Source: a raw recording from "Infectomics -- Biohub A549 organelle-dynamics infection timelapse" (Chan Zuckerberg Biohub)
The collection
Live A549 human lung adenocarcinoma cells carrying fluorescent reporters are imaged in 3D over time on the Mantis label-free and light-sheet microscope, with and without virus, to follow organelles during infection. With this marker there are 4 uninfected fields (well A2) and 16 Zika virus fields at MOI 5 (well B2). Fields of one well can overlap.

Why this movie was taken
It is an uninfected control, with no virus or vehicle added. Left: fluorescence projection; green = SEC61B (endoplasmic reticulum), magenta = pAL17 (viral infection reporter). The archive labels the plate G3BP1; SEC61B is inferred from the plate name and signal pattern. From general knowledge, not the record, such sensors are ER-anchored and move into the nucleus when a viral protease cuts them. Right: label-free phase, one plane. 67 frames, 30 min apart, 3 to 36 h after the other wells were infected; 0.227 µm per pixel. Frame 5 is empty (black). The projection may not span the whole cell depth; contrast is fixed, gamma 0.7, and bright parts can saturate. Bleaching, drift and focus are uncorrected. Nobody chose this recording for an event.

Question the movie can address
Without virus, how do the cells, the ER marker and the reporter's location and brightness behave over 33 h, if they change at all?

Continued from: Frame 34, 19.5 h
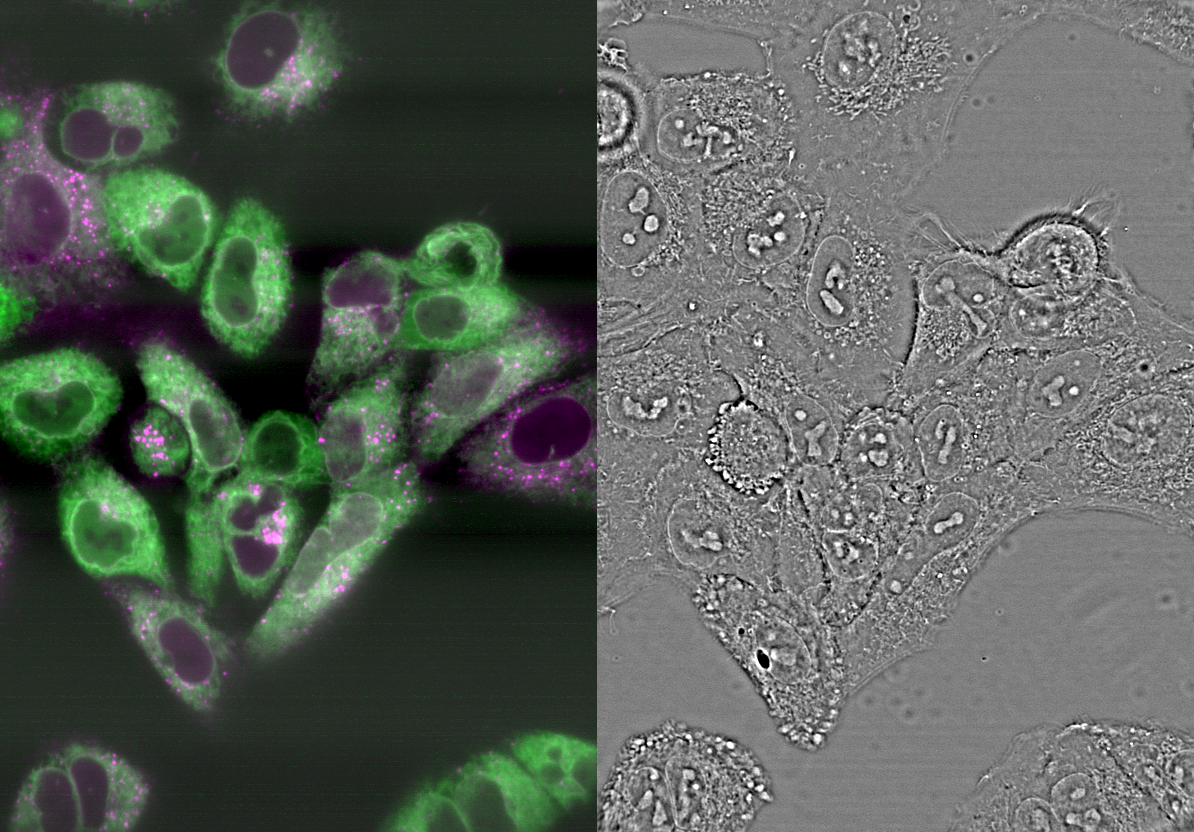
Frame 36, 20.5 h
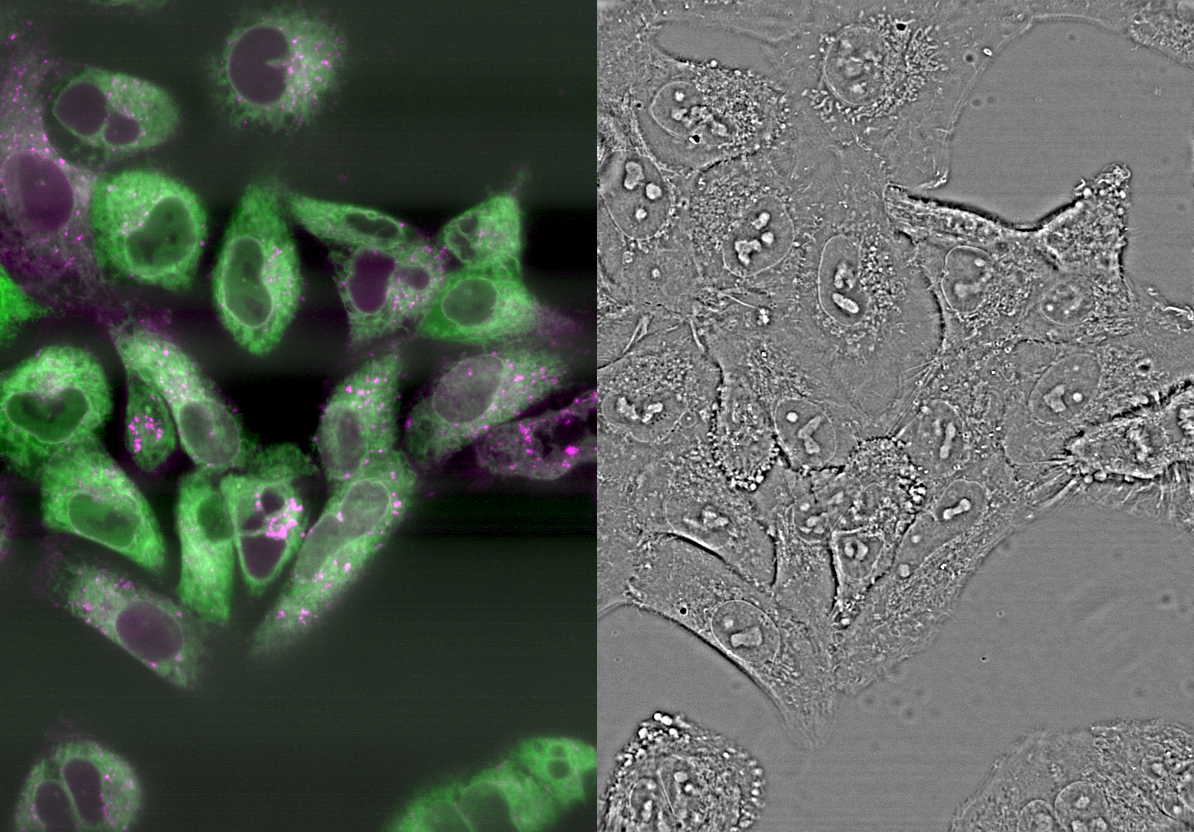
The upper-right corner cell has divided, passing from round to two compact cells between 19.5 and 20.0 h. By 20.5 h the daughters stretch along the free edge, and SEC61B outlines a narrow nucleus in one and a more lobed profile in the other. Neither gains obvious nuclear reporter.

The reporter-rich cell at the island's right edge is probably entering mitosis next. By 20.0 h its large nucleus has an irregular outline, its nucleoli are gone, and its diffuse reporter has fallen nearly to background. By 20.5 h the cell has drawn in on long retraction fibres, with no clear nuclear rim, and its reporter is mostly in puncta and ER-like haze. This fits a nuclear pool dispersing as the envelope opens, or being crowded out by condensing chromosomes.

The fifth cell's lower daughter appears to move its nucleus from above the abnormal product to beside it, leaving a blebbing margin. In the first-division daughter beneath the new division, the small reporter-containing body swings around the main nucleus, favouring a separate micronucleus. The tapered cell spreads smoothly again. The long-rounded upper-left cell leaves view, its fate unresolved.

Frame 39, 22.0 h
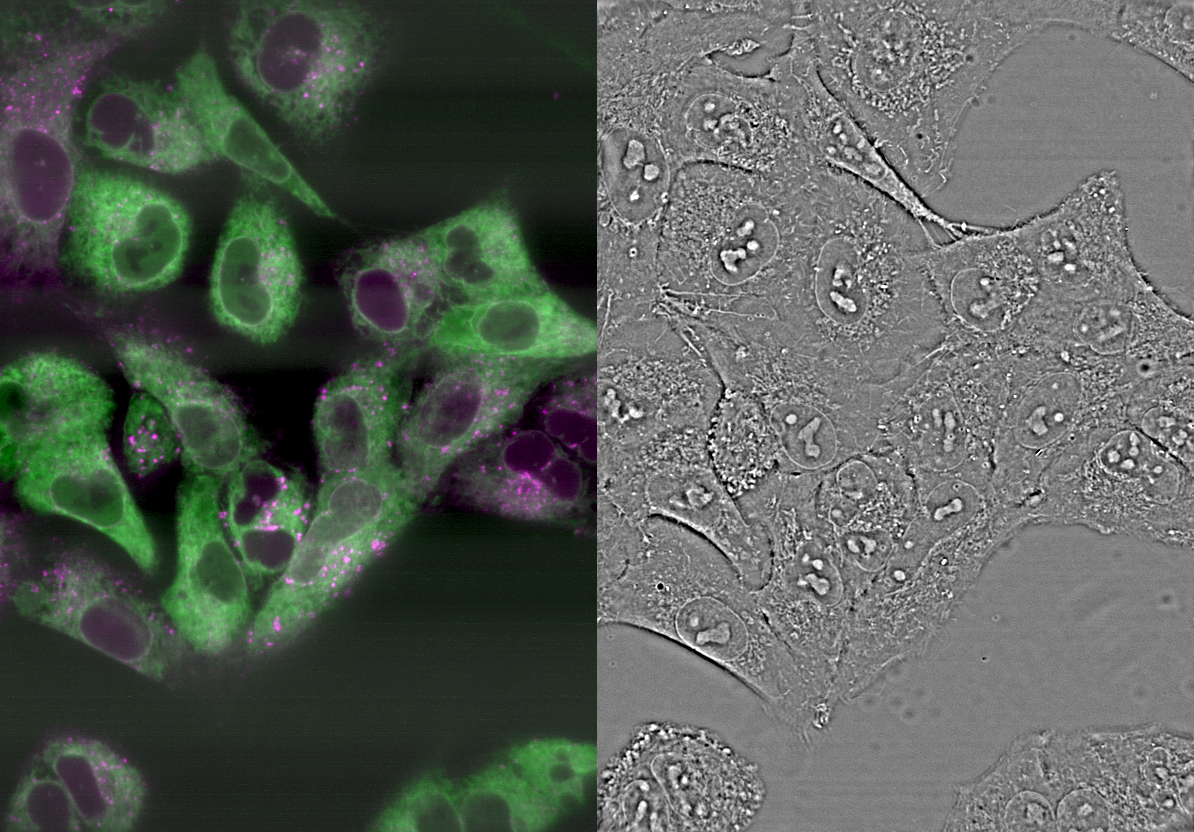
The reporter-rich cell at the island's right edge was indeed in mitosis and has finished. By 21.0 h SEC61B again enclosed compact nuclear compartments. By 22.0 h the visible daughter is flat, with nucleoli and a deeply cleft or paired nucleus; its probable sister lies at the field edge. Diffuse reporter returned to these nuclei within about 30 minutes, at its premitotic level, so open mitosis only briefly disperses this pool, as it did in the first division. A freely importable fragment made without virus would fit, since nuclei with little pool beforehand stay poor afterwards. The puncta regroup at the nuclear cleft. Both fluorescent signals step down by about a tenth at 21.0 h in this and other fields of the well, so that dimming is not biological.

The upper-right daughters separate: one migrates along the free edge toward the cells above, becoming spindle-shaped with a thin trailing process, while its sister spreads with a clearly lobed nucleus.

The abnormal product loses its beaded margin and spreads, its upper nucleus appearing as joined lobes. Its nucleus-poor sibling survives, still beaded. The probable micronucleus fades from 21.0 h; rupture or moving out of view could explain this.

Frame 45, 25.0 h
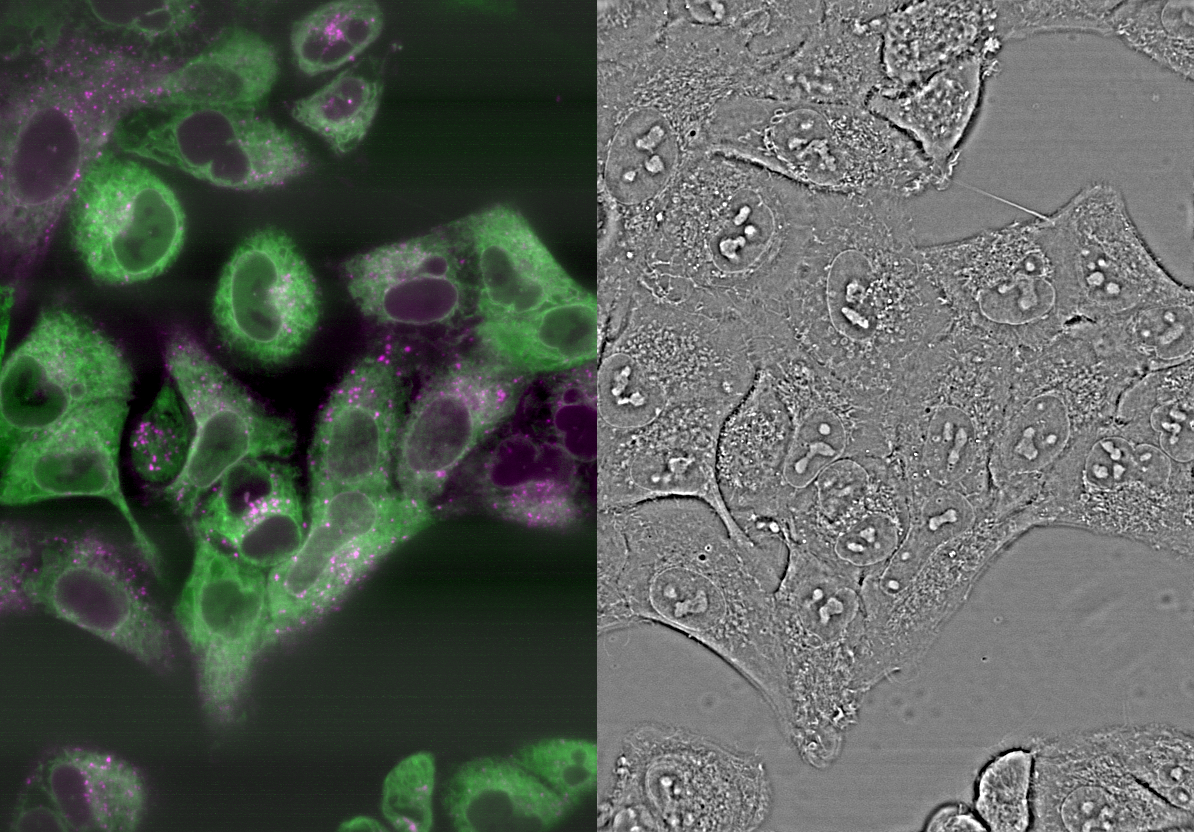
Proliferation continues without virus. The cell above the island has divided: it was still spread with a SEC61B-rimmed nucleus at 23.0 h, round on retraction fibres by 23.5 h, and two daughters by 24.5 h. Its compact SEC61B-bright patch at 23.5 h dispersed by 24.0 h, resembling the fifth cell's transient membrane stack. SEC61B now outlines both daughters' nuclei; reporter puncta lie over or within these profiles, which a projection cannot separate. At the lower edge, another cell rounded by 24.5 h and is now two bodies, probably also dividing.

The migrating upper-right daughter pulled its tail in and broadened, leaving a thin tether to the island, likely an adhesive retraction fibre. Probably the fifth cell's lower daughter pushes a broad protrusion into open substrate.

The small body returns by 23.0 h, round and reporter-filled, so its fading was probably movement out of view rather than rupture. The nucleus-poor sibling loses its beads and remains intact 14 hours on. Nuclear reporter shows no general rise.

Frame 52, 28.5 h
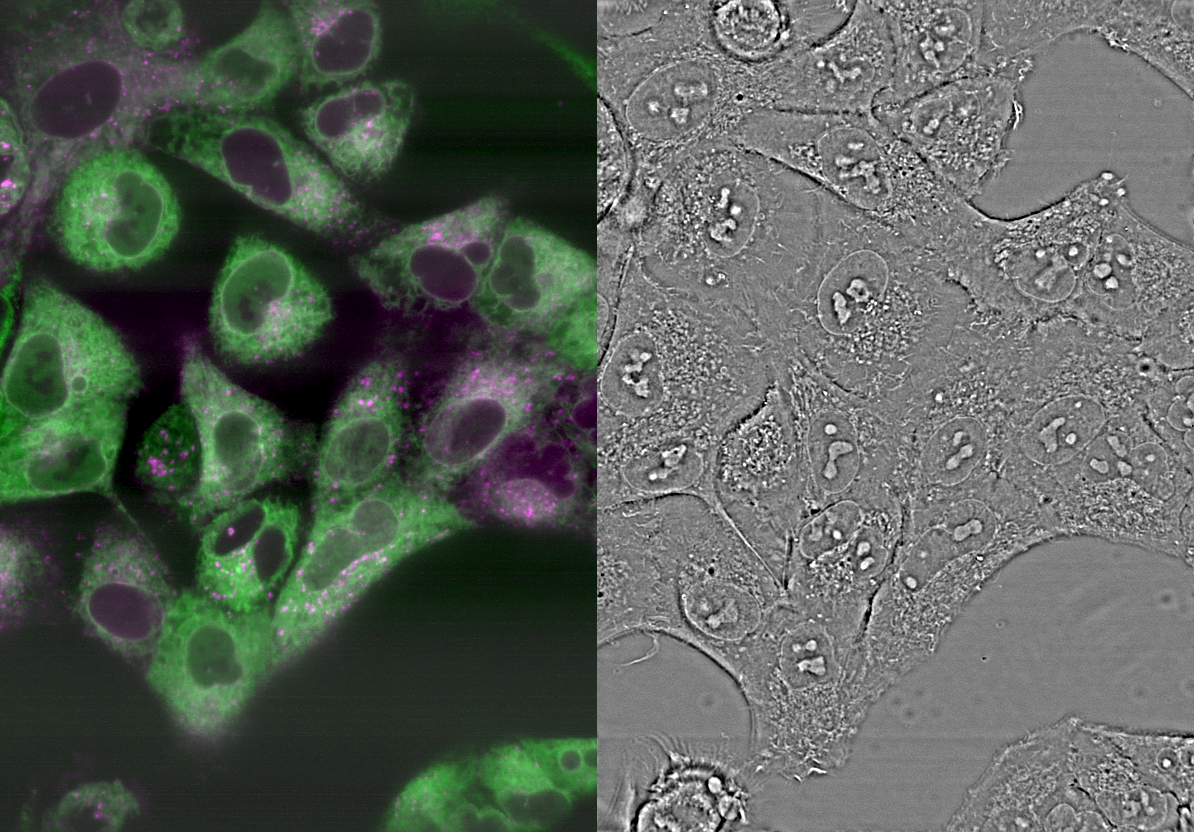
Growth continues without virus while the sheet closes its gaps. At the lower edge, a second cell was round by 26.0 h, furrowed at 26.5 h and two bodies by 27.0 h, so it divided. Three more cells round up together: one at the left edge and one at the top edge are now round, with ER around a clear central space, as expected in mitosis. The lower-left cell rounded abruptly by 28.0 h and is now blebbing on retraction fibres; mitosis fits best, but no daughters are visible, so death remains possible.

The two daughters above the island have spread into joint contact with it where only a tether spanned before. Their nuclei hold weak diffuse reporter, and puncta now mostly lie beside them. In the island's upper-right cell, the small reporter-containing body shows a nucleolus-like spot in phase, strengthening the micronucleus reading.

The abnormal product's nuclei swing side by side. One repeatedly shows a punctum positive for SEC61B and reporter, keeping within the nucleus as it turns. This favours membrane enclosed in a nuclear invagination over passing cytoplasmic puncta; such invaginations carry ER proteins and are common in cancer cells (PMC9243388). Its nucleus-poor sibling stays intact over 17 hours after forming, so existing ER and proteins apparently sustain it. Nuclear reporter still shows no general rise.

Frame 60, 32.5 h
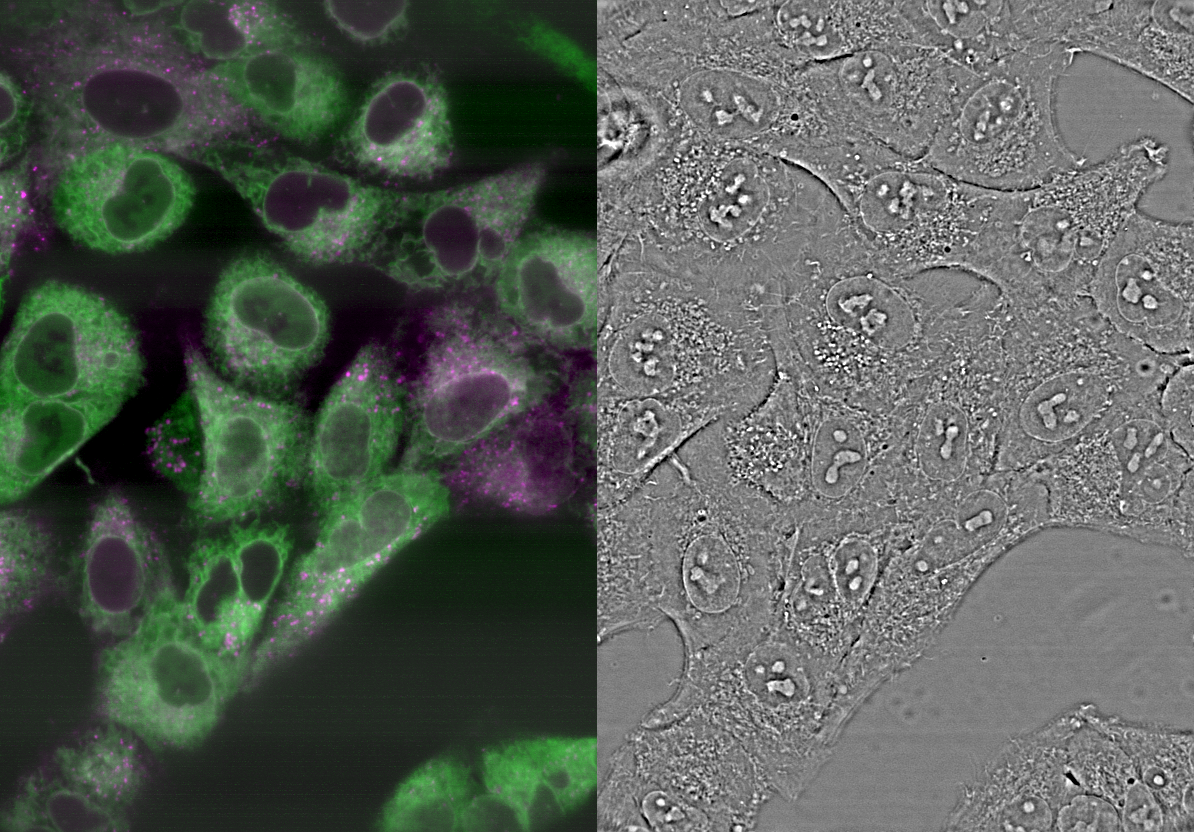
Several mitoses finish together near 29 h. At the left edge, the rounded cell is two bodies at 29.0 h and two daughters with SEC61B-rimmed nuclei by 29.5 h, reporter diffuse in both. The top-edge cell has flattened around a re-formed nucleus. In the blebbing lower-left cell SEC61B encloses small compartments at 29.0 h that become one cleft nucleus with nucleoli, excluding death and fitting mitotic exit, though a daughter pair is not clearly visible. A round body out of focus over the left-edge daughters may be the long-rounded cell returning, but it cannot be followed continuously.

Organelles also reposition in interphase. In the central cell, the indented nucleus turns by roughly a right angle over four hours, and the reporter puncta in its cleft turn with it. Nucleus and Golgi or lysosome cluster therefore seem coupled, probably by microtubule motors. In the cell above, a shallow nuclear notch deepens after 31.0 h and its puncta collect there, so nuclear lobing also arises without division.

A taut process on the leftmost cell lets go between 31.5 and 32.0 h and recoils into an SEC61B-positive stub, so ER extended into it. The abnormal product's intranuclear punctum dims at 32.5 h but keeps its place. Its nucleus-poor sibling persists past 21 hours, and nuclear reporter shows no general rise.

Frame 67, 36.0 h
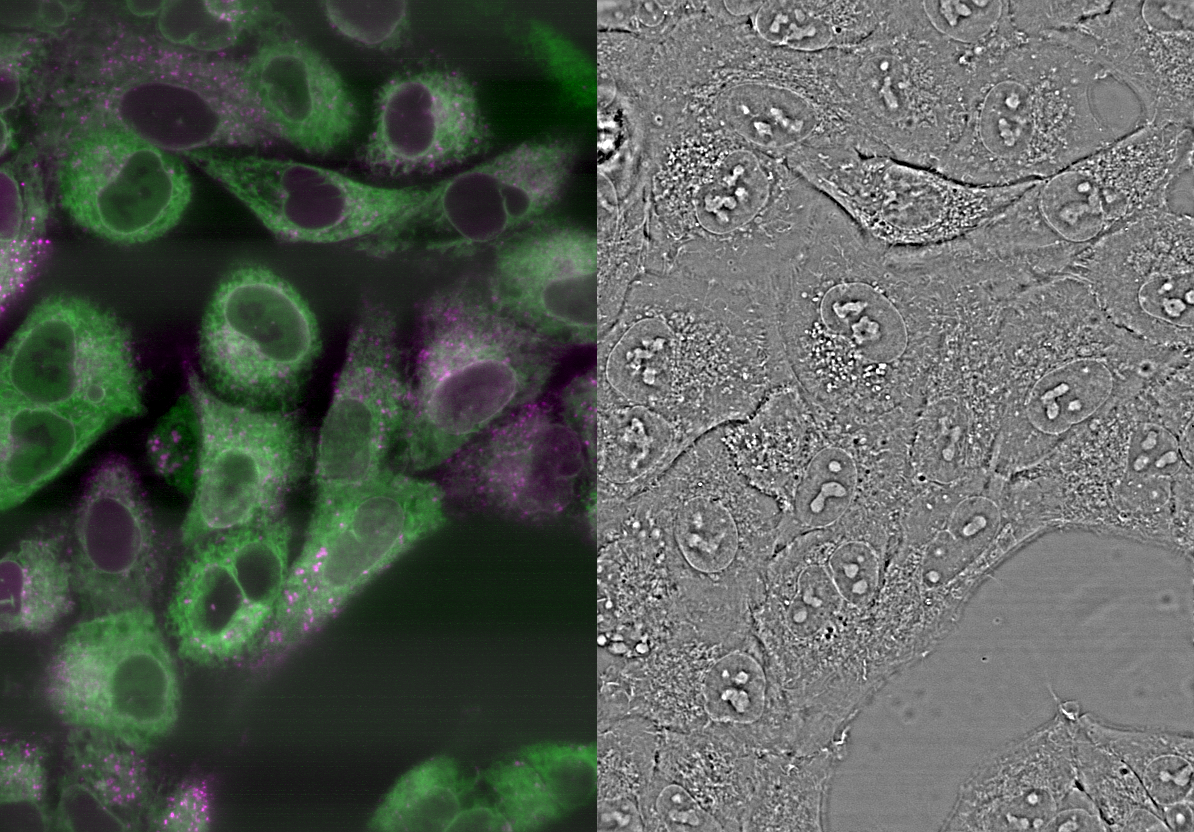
The sheet keeps closing its gaps. The bare patch near its lower left shrinks after 33.5 h and is covered by 36.0 h as cells spread together and a reporter-rich cell moves in; the upper-right gap also contracts. Beside it, the first-division daughter left of the micronucleated cell changes from broad to a compact spindle. Its SEC61B nuclear rim remains but its nucleoli become indistinct, so it may be withdrawing before mitosis, although tension and thickening could look alike. The round body over the left edge becomes irregular and granular from 34.5 h, so that cell, whatever its origin, may be dying.

In the abnormal product, the punctum regains its brightness in both channels and stays within the same nucleus to the end, again fitting trapped membrane. Its nucleus-poor sibling remains intact about 25 hours after forming.

Over 33 hours without virus, SEC61B changes mainly with division and cell shape. Both signals are dimmer than at the start, with bleaching likely. Some nuclei contain diffuse reporter throughout, others little, with no population-wide gain. Infection would therefore be better judged by a large rise within one cell than by nuclear signal alone.

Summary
In these uninfected A549 cells, ER shape follows the cell cycle and cell spreading. In interphase, SEC61B marks dense perinuclear ER and the nuclear rim. At mitosis the cell rounds, the rim gives way to curved ER sheets around a central space, and reporter puncta scatter or border that space. As daughters respread, SEC61B rims their nuclei again and the puncta regroup beside them, probably with Golgi or lysosomes.

At least ten divisions finished, by about 4, 10, 11.5, 16.5, 20, 21, 24.5, 25, 27 and 29 h, several of them at field edges; two more cells probably left mitosis near 29 h. Most took about an hour. One cell stayed round from 7.5 to at least 9.5 h, then gave a large product with multiple or lobed nuclei and a smaller one without a clear nucleus (11–13.5 h). Another stayed round from 11.5 h until it left view near 20.5 h. A round body seen at that edge from about 30 h, irregular after 34.5 h, may be the same cell, possibly dying; no other death was seen. By 36 h the loose island was a nearly continuous sheet with one large gap remaining.

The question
The movie answers this partly. Without virus, cells kept dividing and the ER showed no lasting collapse or reorganisation. Reporter location was stable across the population but differed between cells: some nuclei held diffuse reporter throughout and others little. The pattern changed briefly at mitosis. Nuclear reporter fell by half or more at 3.5 h in the first division and nearly to background at 20.0–20.5 h in the right-edge cell, and was back within 30–60 minutes. A dim nuclear pool therefore does not indicate infection. A large rise may: in one Zika-infected field, bright reporter-dominated patches, mostly nuclei, rose from 3 to 11 while SEC61B gathered into clumps, whereas here they fell from 3 to none.

Brightness fell rather than rose. Followed nuclei lost half or more of their reporter signal, and SEC61B dimmed too. Bleaching is likely, and shared steps at 21.0 and 28–29 h across this well's fields are instrumental. Row-dependent background makes nuclei in different parts of the field hard to compare. One field, missing fluorescence at 5.0–5.5 h and an inferred ER marker limit the answer.

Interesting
1. The small product of the abnormal division stayed intact for about 25 h (11–36 h), keeping ER and puncta without a visible nucleus. It may be an anucleate cytoplast living on inherited RNA and protein. Survival is clear; absence of DNA is only probable. A live DNA dye with full-depth imaging would test this, and a nascent-protein label would show whether it still translates.

2. Nuclear reporter left and re-entered nuclei with envelope breakdown and re-formation in the first division and the right-edge cell, while nuclei with little pool before division stayed poor. This suggests a free, importable fragment made without viral protease. I am moderately confident, because condensed chromosomes could exclude reporter and out-of-focus ER adds haze. An uncleavable reporter, immunoblots of sorted cells and import inhibition would test it.

3. A small reporter-containing body beside a first-division daughter's nucleus, seen repeatedly to 36 h and with a nucleolus-like spot, is probably a micronucleus with a largely intact envelope. Its origin in that division is less certain, since a thin bridge could connect it to the main nucleus. In the abnormal product, a punctum positive for SEC61B and reporter stayed within one nucleus through much of 12–36 h, probably membrane in an envelope invagination. DNA, lamin B1 and cGAS labelling, with photobleaching of the body, would test both.

